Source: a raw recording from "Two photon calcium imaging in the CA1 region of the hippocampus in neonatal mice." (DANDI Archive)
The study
The authors use two-photon calcium imaging in hippocampal CA1 of unanaesthetised, head-fixed mouse pups aged 5 to 12 days, usually recording spontaneous movements too. They ask how the activity of pyramidal cells and inhibitory interneurons relates to the pup's own movements, and whether that changes with age.

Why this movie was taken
It is one of many recordings of spontaneous activity, not chosen for what it shows. Postnatal day 5, GAD-Cre pup, upper part of the CA1 pyramidal layer. One grey panel shows GCaMP6s, virally expressed in pyramidal cells and interneurons; brightening reports calcium rises. The tdTomato channel identifying interneurons is not shown, so cell types are not labelled. No stimulus. Recorded behaviour: startles at 3.2, 7.8, 14.3, 23.6, 28.4, 35.1, 41.6, 46.3, 56.5 s; right forelimb movements at 3.9, 26.9-28.1, 43.3-44.8 s; right forelimb twitches at 15.2, 34.0-35.0, 36.7-37.9, 52.6 s. The clip is 168 frames over 59.36 s, about 0.36 s apart, each averaging 3 raw frames, excerpted from a longer recording. Nominally 1 µm per pixel after 2x enlargement; motion-corrected by the authors, edges trimmed, lightly smoothed, fixed contrast. Body movements can still shift the focal plane and mimic brightness changes. Orientation is not known.

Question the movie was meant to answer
Which cells change in calcium signal, when, and does this bear any relation in time to the pup's movements?

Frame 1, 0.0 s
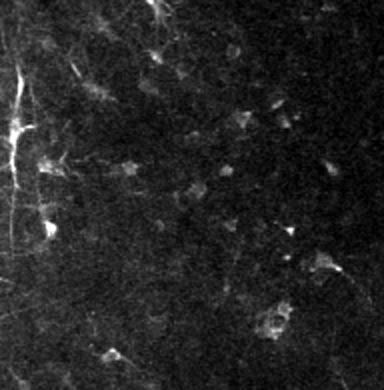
This is the CA1 circuit of a five-day-old pup, in which immature pyramidal cells and GABAergic interneurons are still wiring together. When a neuron fires, calcium enters through voltage-gated channels and binds GCaMP6s. The signal rises within a fraction of a second and fades over a second or more, so it smooths over individual spikes. In other work on newborn rats, twitches and startles are thought to send sensory feedback through the entorhinal cortex and trigger early sharp waves in CA1, although such waves can also arise without movement (PMC10217913). At this age movements therefore tend to be followed by hippocampal activity, before inhibition matures. The recording asks which cells here follow that pattern.

The first listed startle is at 3.2 s, so no listed movement within the clip comes before this frame, but movements before the clip are unknown. Most somata are dim, several of them rings around dark nuclei, as expected of an indicator largely excluded from the nucleus. A few neurons stand out, notably an elongated cell with long processes and a side branch, and a compact bright soma near it. The elongated cell's shape suggests an interneuron, but that is a guess without tdTomato. One frame cannot separate high resting calcium from strong expression or a transient under way, so these brightnesses are not a safe resting baseline.

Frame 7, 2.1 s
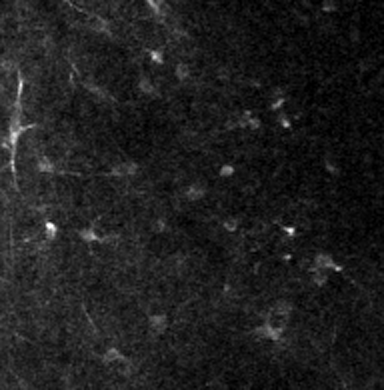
Several neurons lose signal together over these two seconds, including the elongated cell, its neighbour with branched processes, the ring-shaped cluster and a soma at the far edge. Fading over a second or more fits GCaMP6s decay after firing that preceded the clip, which would make the first frame a partly active state and a poor baseline. However, some fine processes vanish while others appear, and the ring cluster changes outline, so the tissue has probably also shifted slightly in depth. The dimming therefore cannot be read as calcium decay alone.

Against this decline, a multipolar neuron beside the compact bright soma goes from barely visible to clear between about 0.7 and 1.4 s, its dendrites included, then begins to dim. That time course suits a burst of firing, but the cell may simply have moved into focus. If it fired, it did so nearly two seconds before the first listed startle, so no listed movement within the clip preceded it.

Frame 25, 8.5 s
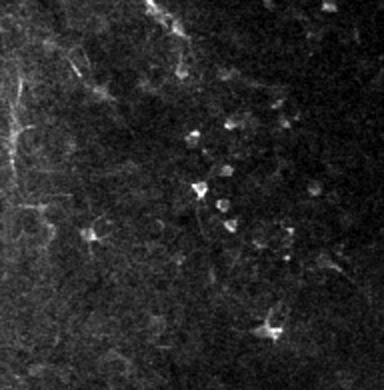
Two brief bouts of activity involve mostly different small somata. In the first, three of a scattered handful are already faintly brighter at 2.8 s, and the handful is clearly bright by 3.2 s; two of them, including one with a dark nucleus, are brighter at 4.3 s, and most have faded by 6.4 s, as expected of GCaMP6s. The first faint rises come about 0.3 s before the 3.2 s startle, so the startle probably did not start this bout, though it and the forelimb movement at 3.9 s may have enlarged it.

The second bout is better timed to a startle: at 7.5 s these cells are dark or faint, one brightens in the frame that contains the 7.8 s startle, and by 8.5 s a cluster of somata is bright. A second compact soma, inside this cluster, barely changes, so a focal shift alone is unlikely, although processes elsewhere do change. This order fits sensory feedback recruiting CA1, but two events cannot establish it.

The multipolar neuron fades and then returns with its dendrites by 6.0 s, between startles, which makes firing independent of movement somewhat more plausible. It is brighter still at 8.2 s, so it probably joins the startle bout as well.

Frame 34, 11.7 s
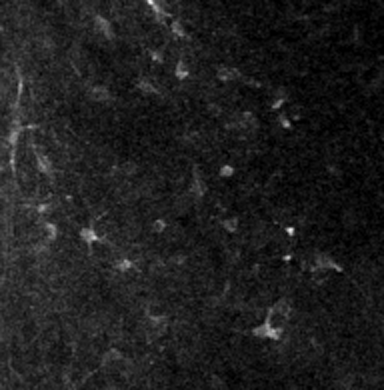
The startle-associated bout dies away while other neurons take over, so activity outlasts the movement. Most of the cluster bright at 8.5 s fades over the next one to three seconds, consistent with calcium clearance and GCaMP6s decay, while the compact soma within it keeps its steady signal. By 9.2 s two somata outside the cluster have brightened strongly, a round, ring-shaped cell and a soma with a short process. They fade through 11.7 s, suggesting a short burst of firing. They rise roughly 0.7 to 1.4 s after the 7.8 s startle, so they may be late recruits of the same bout or spontaneously active.

From 10.0 s the reading is less secure: a triangular soma in the cluster becomes elongated and another cell appears, so depth probably shifted. Even so, the multipolar neuron lights up again along fine, beaded neurites at 10.7 s, its third episode apart from the startle bout, and a small neighbour appears by 11.4 s. Firing is plausible, with no movement listed since 7.8 s.

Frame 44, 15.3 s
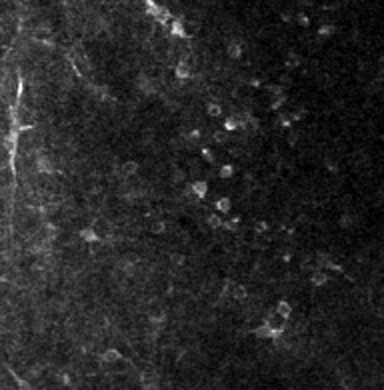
The CA1 network falls quiet and is then broadly recruited around the 14.3 s startle, the clearest movement-associated response so far. Between 11.7 and 13.5 s most neurons dim, including the multipolar neuron, which loses its fine neurites, as expected when firing stops and calcium is cleared; one small soma flares briefly at 12.8 s. Another small soma brightens by 13.9 s, about 0.4 s before the startle, so the startle cannot have recruited it. By 14.6 s neurons at the far edge and the multipolar neuron have brightened. By 15.3 s many small, ring-shaped somata are active around the steady compact soma, along with the elongated cell and its surrounding neuropil.

This staggered spread over about a second fits feedback from the startle, though internally generated activity could look the same, and the early soma shows that some was already under way. The 15.2 s twitch is probably too late to have started it. Newly visible processes suggest some depth shift, but the compact soma's stability argues against that explaining everything. The bulk of the recruitment still follows the startle, as it did after 7.8 s.

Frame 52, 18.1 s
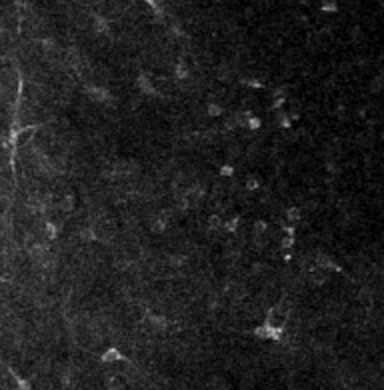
The bout around the startle moves on to a second set of neurons and then subsides. The somata active at 15.3 s fade over the next one to two seconds, while others rise: the ring-shaped soma with tapering processes is brighter by 15.6 s, one small soma becomes intensely bright by 16.0 s, and a short column of mostly ring-shaped cells lights up between 16.0 and 16.4 s. These later cells then dim through 18.1 s, a decay that suits GCaMP6s after a short burst of firing. The compact soma stays fairly steady, so the turnover is not all a focal shift, though altered processes on the elongated cell and beside the multipolar neuron show that depth did change somewhat.

The second set rises about 0.4 to 1.2 s after the 15.2 s twitch, so its feedback may have recruited them. They could equally be late participants in the startle bout, like the stragglers near 9.2 s. Another faint ring-shaped cell appears at 17.4 s, with no listed movement just before it.

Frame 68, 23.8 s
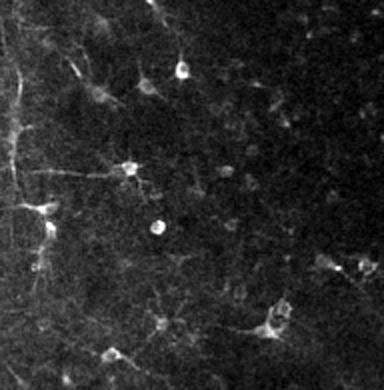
CA1 goes quiet and then reactivates before the listed startle at 23.6 s, the reverse of the order seen around 7.8 s. The previous bout decays until about 21.7 s, when most neurons are dim. By 22.0 s the round soma last active at 9.2 s jumps from a faint ring to intensely bright, and a neuron with a thick process beside the elongated cell has lit up. By 22.7 s two neurons with tapering processes have joined them, one very strongly. None follows a listed movement within the preceding six seconds, so internally generated activity is plausible, though an unlisted movement is possible.

By 23.8 s a neuron with a long process, a large branched neuron with a ring-shaped cell beside it, and a star-shaped cell not seen active before are bright too. The last two were already rising in the frame that contains the startle, so they may belong to the same build-up; the long-process neuron jumps only at 23.8 s, just after it. Many participants have prominent processes, so they are possibly interneurons, while many previously active small somata stay dim. New processes hint at some depth shift, but the round soma brightens in place while the compact soma changes little.

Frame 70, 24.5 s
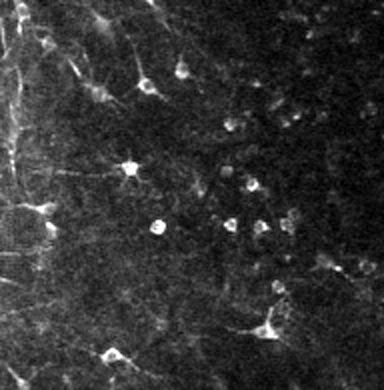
Small somata now join the bout, giving CA1 a second phase of recruitment that clearly follows the 23.6 s startle. At 23.8 s these cells are faint or undetectable. By 24.2 s several appear as dim rings, and by 24.5 s at least four near the compact soma are bright, with another beside the large branched neuron. The neuropil has brightened too, to roughly twice its level before the build-up, so many unresolved neurites are active and this is the broadest recruitment so far. The delay of roughly 0.6 to 0.9 s resembles the sequences after 7.8 s and 14.3 s, and fits sensory feedback reaching cells that stayed dim during the earlier build-up. They could instead be pyramidal cells driven by the already active process-bearing neurons. That needs excitatory GABA, which is uncertain at this age: in intact rodent hippocampus a GABA agonist still raised CA3 firing in some P4-5 preparations, while synaptic GABA inhibited it in a P5 example (PMC3587803). Neither cell type nor that link is shown here.

The steady compact soma and the stepwise brightening argue for calcium entry, yet new processes and somata at the elongated cell's edge suggest some depth shift. The star-shaped cell loses its neurites within 0.7 s, fast for GCaMP6s decay, so focus probably contributed to its appearance.

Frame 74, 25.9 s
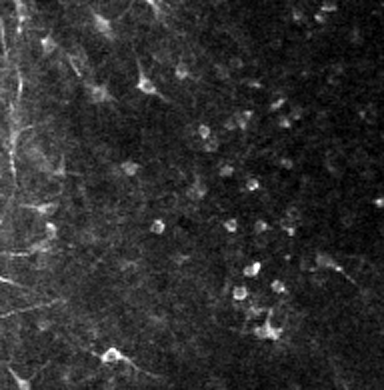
The startle bout passes to a third set of CA1 neurons as its early participants recover. The neuron with the long process dims step by step, its thin process dropping out of view well before its soma. The round soma fades more slowly and its dark nucleus shows again. Such gradual declines suit calcium clearance and GCaMP6s decay once firing stops. Two neurons with tapering processes stay bright, so they may still be firing.

Meanwhile a soma near the large branched neuron, barely detectable at 24.9 s, is bright by 25.2 s. A close pair beside it is faint at 25.2 s and intense by 25.6 s, and two ring-shaped cells emerge further away. These cells rise about 1.3 to 2 s after the 23.6 s startle and before the 26.9 s forelimb movement, like the late recruits near 9.2 and 16.4 s. Relay through local circuits is possible, as is independent firing. The branched neuron's changing processes suggest slight depth shift, but neighbouring small somata stay in place.

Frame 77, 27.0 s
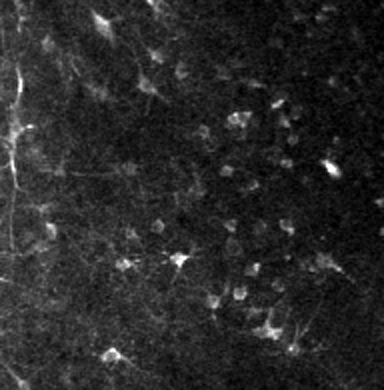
A new group of CA1 neurons, several of them with processes, becomes active before the 26.9 s forelimb movement, while the small somata of the startle bout recover. A neuron with radiating processes, barely detectable at 25.9 s, rises at 26.3 s and is intense by 26.7 s. An elongated soma among the small cells goes from faint to very bright between 26.3 and 26.7 s, and two further neurons with processes appear. Their rise before the listed movement, as in the build-up before 23.6 s, fits internally generated activity or late relay from the startle. Activity linked to preparing the movement is also possible.

At 27.0 s another branched neuron and a pair of small somata are bright, too close to the movement to tell which came first. The close pair, several ring-shaped cells and one neuron with tapering processes dim gradually, as expected of GCaMP6s decay. New fine processes suggest some depth shift, but the compact soma's stability and the small somata staying in place make it an unlikely sole cause.

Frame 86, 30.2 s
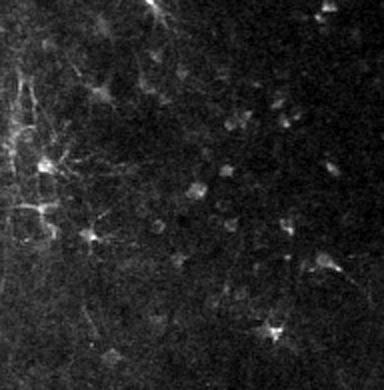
CA1 mostly recovers during the 26.9–28.1 s forelimb movement, then the 28.4 s startle is followed by activity in mainly process-bearing neurons. The branched neurons and small somata bright at 27.0 s fade gradually, as expected of GCaMP6s decay; the extra dimming and softness at 28.4 s may be motion blur. One soma beside a neuron with a tapering process brightens by 27.7 s and fades by 29.1 s, so the forelimb movement has at most a sparse correlate here.

By 29.1 s, within 0.7 s of the startle, a multipolar neuron lights up along its beaded dendrites, with the triangular cluster soma and a pair at the far edge. The multipolar neuron seen active earlier, faint then, is intense by 29.9 s. The order again fits sensory feedback. Most small somata are not re-recruited, perhaps because they fired recently, but two neurons that fired near 26.7 s brighten a second time by 28.8–29.1 s, so recent firing does not exclude a cell.

The elongated cell's changed processes indicate a depth shift around the startle, so the first multipolar neuron's sudden appearance is ambiguous. The other brightens afterwards, while a nearby ring-shaped cell stays steady, making firing more plausible.

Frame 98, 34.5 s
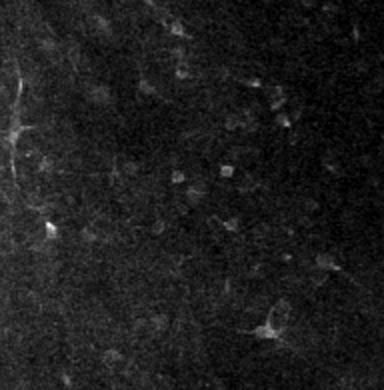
CA1 settles into a quiet stretch of about three seconds from 31.6 s, with no movement listed between 28.4 and 34.0 s, and the neurons active after the 28.4 s startle recover. The first multipolar neuron's beaded dendrites fade by 31.6 s, but its soma takes until about 33.8 s. Thin dendrites probably clear calcium faster, having more membrane per volume, though their weaker signal also reaches background sooner. The second multipolar neuron and its neighbour with a forked process dim similarly, which strengthens the reading of activity followed by GCaMP6s decay.

Activity is sparse rather than absent: a soma with short processes brightens by 33.1 s and a small round soma by 33.8 s, both before the 34.0–35.0 s forelimb twitches, so neither is a response to them. By 34.5 s the soma beside the elongated cell that was bright at the start of the clip is bright again, an order compatible with twitch feedback. However, its outline has also changed, and the clearer elongated cell suggests a depth shift, although the compact soma remains steady. No cluster has been recruited yet.

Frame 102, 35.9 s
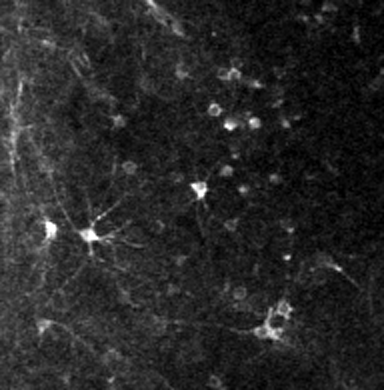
The CA1 network comes out of its quiet stretch with strong recruitment after the 35.1 s startle, one process-bearing neuron peaking first and a mixed set rising alongside or just behind it. The 34.0–35.0 s twitches had recruited no cluster by 34.8 s, so the startle is the better-timed trigger, though delayed twitch feedback could add.

At 35.2 s smeared, doubled outlines betray movement, yet the multipolar neuron and the triangular soma are already rising. By 35.5 s the multipolar neuron is intense along its radiating, beaded dendrites, and at least one small soma is already past half its rise. At 35.9 s the multipolar neuron remains bright while several small somata, some with dark nuclei, reach higher signal. The soma beside the elongated cell becomes intense, and the large branched neuron and the ring-shaped cell beside it climb. Unlike the 23.6 s bout, process-bearing neurons do not lead as a group. The stagger fits sensory feedback engaging cells in sequence; brighter signal in small somata could also reflect slower indicator build-up.

The elongated cell's altered processes show a depth shift, which may exaggerate the dendrites. However, the multipolar soma was faintly visible in place beforehand, and small somata kept brightening after the smear cleared, so calcium entry is probable.

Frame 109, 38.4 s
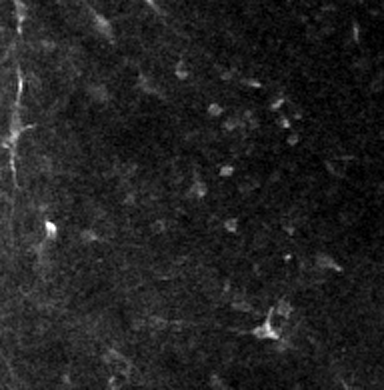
CA1 winds down from the startle bout, and the 36.7–37.9 s forelimb twitches recruit no new cluster. One more late participant joins first: a faint ring- or wedge-shaped soma below the triangular cell is bright by 36.3 s, about 1.2 s after the startle and before these twitches, like the stragglers of earlier bouts. It then dims along with the others. The multipolar neuron loses its radiating dendrites by about 37.0 s and most of its somatic signal by 38.4 s, while the triangular soma and small ring-shaped cells fade more slowly. This graded, staggered decline fits firing that has stopped, followed by calcium clearance and GCaMP6s decay, and supports reading the 35.5 s brightening as real activity.

During the twitches, one ring-shaped soma already active in the bout brightens a further step at 37.0 s, and a small soma at the edge of the cluster becomes visible by 37.3 s. The normally steady compact soma also gains about a third between 36.6 and 37.3 s. These are at most sparse correlates, because the elongated cell sharpens and gains its side branch over the same period, suggesting another depth shift.

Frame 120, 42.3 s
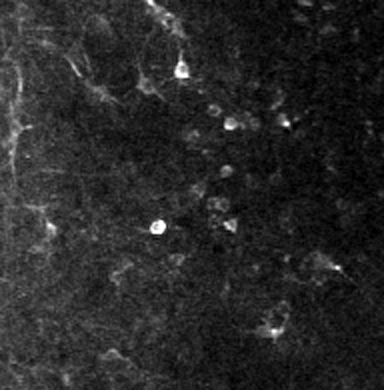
CA1 falls quiet, produces a small bout with no listed movement just before it, and is then recruited more broadly after the 41.6 s startle. Most somata dim until 39.8 s. By 40.2 s a small soma at the cluster's edge is intensely bright, and two ring-shaped cells appear beside the wedge-shaped soma, which also brightens by 40.5 s. They brighten over 2 s after the last twitch and about 1.4 s before the startle, so internally generated activity is plausible. The edge soma and one ring dim by 42.3 s, as expected after a short burst, while the wedge-shaped soma rises again.

At 41.6 s the next group is still largely dim. By 42.3 s the round soma and one with a tapering process have gone from faint rings to very bright, joined by a small soma and several process-bearing neurons. This again fits sensory feedback within about 0.7 s. The forked neuron's altered process and the new neurites suggest a depth shift, but the two brightest somata rise in place while the compact soma within the cluster stays steady, so calcium entry is probable there.

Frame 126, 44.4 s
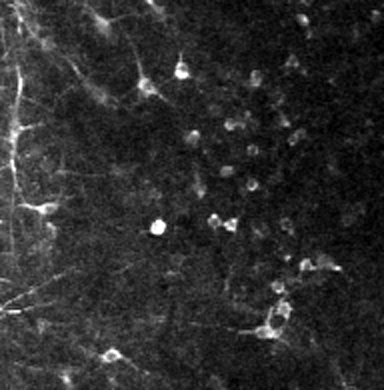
CA1 keeps recruiting neurons for nearly three seconds after the 41.6 s startle, in waves that run into the 43.3–44.8 s forelimb movement. By 42.7 s another soma near the cluster is bright, and a neuron with tapering processes near the far edge is climbing; both precede the listed movement, so they probably belong to the startle bout. By 43.4 s a ring-shaped soma beside the cluster and the ring-shaped group have brightened, too close to movement onset to order.

At 44.1–44.4 s several more small somata emerge as rings, about a second into the movement. Movement feedback or a late startle tail would both fit, whereas the 26.9–28.1 s movement had only a sparse correlate.

The round soma stays intense with its nucleus masked, suggesting continued firing, slow decay or a signal beyond the display range. The elongated cell sharpens and new neurites appear, so a depth shift probably contributes to the later brightening, especially of process-bearing neurons near it. Small somata that rise stepwise in place are safer candidates for calcium entry.

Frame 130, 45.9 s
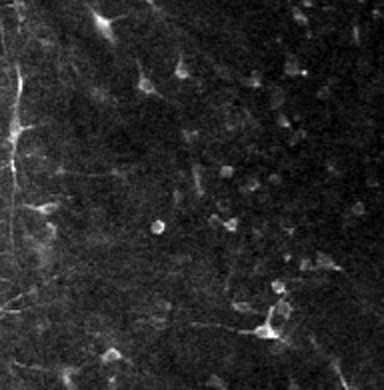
CA1 winds down as the 43.3–44.8 s forelimb movement ends, with no new cluster in the second after it. The small ring-shaped somata that emerged around 44.1–44.4 s dim stepwise, several being barely detectable by 45.5 s, so their activity was brief. Their decline fits calcium clearance and GCaMP6s decay, but does not settle whether the movement or the startle tail recruited them.

The round soma fades more slowly, and its dark nucleus shows again by 45.9 s. Its earlier solid appearance therefore came from a signal at the limit of the display, now decaying as firing slows or stops.

A neuron with processes at the far edge instead brightens through 45.1 s and stays bright. Firing is possible, but its outline changes too, and a small bright spot and new processes appear by 44.8 s, so depth probably shifted. A ring-shaped soma beside the large branched neuron, already active at 44.4 s, brightens a second time in place by 45.5 s, a safer candidate for activity before the 46.3 s startle. The steady compact soma argues against a shift explaining all the fading.

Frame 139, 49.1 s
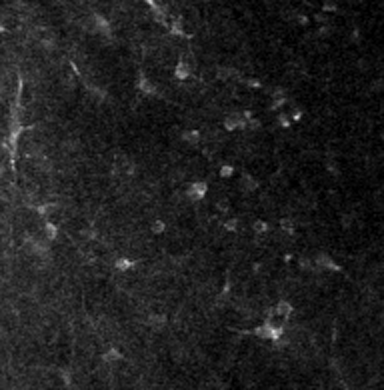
CA1 is recruited again after the 46.3 s startle, in two steps, and then subsides. At 46.2 s the participants are dim. By 46.9 s a soma with a tapering process is intense around its dark nucleus, and a faint soma within the cluster has become very bright. By 47.3 s another small soma at the cluster's edge is intense, and by 47.6 s a process-bearing neuron beyond the cluster, while a ring-shaped group keeps rising to about 48.0 s. This order again fits sensory feedback with later relay, although independent firing could supply the late cells.

The first soma loses about a quarter of its signal by 47.6 s, and most others have dimmed by 49.1 s, consistent with calcium clearance. Two faint rings appear near the cluster by then, with no listed movement since the startle.

Depth also changed: the far-edge neuron fades abruptly at the startle, too fast to report calcium safely. The triangular soma brightens strongly by 47.3 s where only an elongated profile had shown, then halves over about 1.4 s; the outline change betrays some shift, but the smooth decay and its similar flares after earlier startles favour firing. The first two somata rise in place beside the steady compact soma, making firing more probable there.

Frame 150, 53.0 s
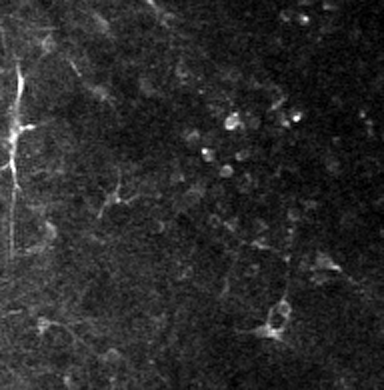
CA1 goes quiet after the 46.3 s startle bout and then begins a new build-up that turns into broad recruitment around the 52.6 s forelimb twitch. One ring-shaped soma flares at 49.8 s and dims by 50.5 s, and a beaded neurite shows at 51.2-51.5 s, both without a listed movement. Most other somata fade, as expected of calcium clearance.

By 52.3 s, before the twitch, a small soma above the compact soma is intense and another at the far edge is rising, so the twitch cannot have started this bout. By 53.0 s, 0.4 s after it, a faint cluster soma has become very bright, with another at the cluster's edge, a branched neuron not clearly active since a faint appearance at 18.5 s, and a distant process-bearing neuron. Twitch feedback may have amplified an internally generated build-up; the earlier twitches recruited no cluster.

The elongated cell brightens along its length, beginning by 52.3 s, but also gains branches, so a depth shift probably contributes. The steady compact soma makes firing likelier in the cluster.

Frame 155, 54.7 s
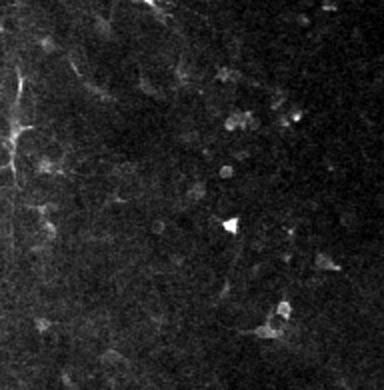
CA1's bout around the 52.6 s twitch passes to a few later neurons and then subsides, with no further movement listed in this interval. The cluster soma and its bright neighbour at the cluster's edge stay intense until about 53.3 s and dim stepwise by 54.7 s, while another small soma near the compact one fades by about 54.0 s, consistent with GCaMP6s decay after short bursts. Meanwhile a ring-shaped soma below the cluster brightens in place from 53.0 to 53.7 s, about 1.1 s after the twitch. Delayed feedback, local relay or continuation of the earlier build-up would all fit.

The wedge-shaped soma that was a late participant at 36.3 s jumps from a faint profile to very bright between 53.0 and 53.3 s and stays near the display limit to 54.7 s. It brightens in place, so strong and perhaps sustained firing is the likelier reading. New neurites near the elongated cell do point to a depth shift, and the branched neuron that appeared at 53.0 s is losing its neurites by 53.7 s, so focus may have contributed to it. The compact soma's stability makes calcium changes safest to infer in somata that rise in place.

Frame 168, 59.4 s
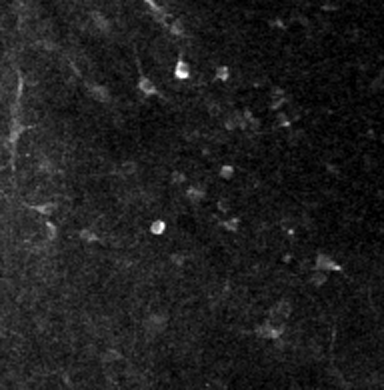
CA1 quiets after the twitch bout and is then recruited just after the 56.5 s startle. The wedge-shaped soma dims stepwise until 56.9 s, keeping its outline, as expected of GCaMP6s decay after strong firing. At 56.5 s the round soma is still a faint ring. By 56.9 s it is bright around its dark nucleus, the multipolar neuron shows long radiating dendrites, and the triangular soma and another process-bearing neuron rise. By 57.2 s the round soma has filled in and a soma with a tapering process is intense, its neighbour following by 57.6 s, while the dendrites have mostly faded by 57.9 s. The staggered order fits sensory feedback followed by local relay. Their signal then declines, and the round soma's nucleus shows again by 59.4 s, as expected of GCaMP6s decay.

A far-edge neuron gained neurites before the startle, and the dendrites' brief appearance may include a depth shift, but the round soma rises in place beside the steady compact soma. Across the clip, startles are often followed by recruitment, yet activity also arises without listed movements.

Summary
The immature CA1 network alternated between quiet spells and bouts in which shifting subsets of neurons probably fired. Single bouts lasted about two to three seconds, and two long active stretches (about 23–31 and 42–48 s) ran several together. Calcium entering during firing raises the GCaMP6s signal, which then fades over seconds. Small somata joined after the 7.8 s startle, and a broader group, including the multipolar neuron, around 14.3 s, with further cells still active to 18.1 s. Near 23.6 s a build-up began by 22.0 s, before the startle, and small somata joined afterwards as the neuropil doubled in brightness, the broadest recruitment of the clip. Mainly process-bearing neurons responded after 28.4 s (still bright at 30.2 s), and a mixed group after 35.1 s. The bout after 41.6 s ran into forelimb movement, with many cells active at 44.4 s. Smaller bouts followed 46.3 s and 56.5 s, the last decaying by 59.4 s. Known work suggests that movement feedback reaches CA1 through the entorhinal cortex (PMC10217913); this pathway was not imaged. Intermittent depth shifts make some changes in fine processes unreliable.

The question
Partly answered. Neurons newly brightened within about a second of all nine startles, and onsets of brightening were about twice as frequent in the 1.4 s after startles as when startle times were shifted along the clip, which no shift matched. The triangular cluster soma rose after eight of nine. Yet a few cells rose first at 2.8 and 13.9 s, just before the 3.2 and 14.3 s startles, and a build-up at 22.0–23.1 s preceded 23.6 s. Forelimb events had weaker links, not clearly above chance with so few: 26.9–28.1 s and 36.7–37.9 s had sparse correlates, while 15.2, 43.3–44.8 and 52.6 s overlapped ongoing bouts. Activity at 22.0–22.7, 40.2 and 52.3 s had no listed movement just before it. Twitches need not be weak triggers in this pup: in another recording of it, deeper in the layer, five bouts began around listed twitches. The movie shows an association, not causation; one minute of frequent events and movement-linked depth shifts limit it, and pyramidal cells cannot be separated from interneurons.

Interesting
1. Process-bearing neurons brightened before small somata around 23.6 s. Early interneurons may excite pyramidal cells, but whether GABA still excites at this age is uncertain (PMC3587803), and the small cells may simply be reached later by the startle. Confidence is low, because other bouts, including 35.1 s, mixed both kinds from the start. The tdTomato channel, faster imaging and interneuron silencing would test it.

2. Two somata recurred differently. The triangular one flared after almost every startle and halved over one to three seconds, so it may receive strong movement feedback. The round one fired at 9.2, 22.0, 42.3 and 56.9 s, three times after a startle and once without a listed movement, so it may be reached by both internal and sensory drive. The recurrence is fairly certain, though the triangular cell's changing outline means depth shift contributes; the inputs are guesses. Longer recordings and targeted stimulation would test them.

3. The compact soma inside the cluster stayed visible and fairly steady while its neighbours flared, apart from a rise of about a third near 37.0 s that coincided with a depth shift. It may be silent, not yet connected, or have persistently high calcium or indicator expression. The steadiness is fairly secure, the cause unknown. Targeted patch recording with calcium imaging, plus its tdTomato identity, would distinguish these.

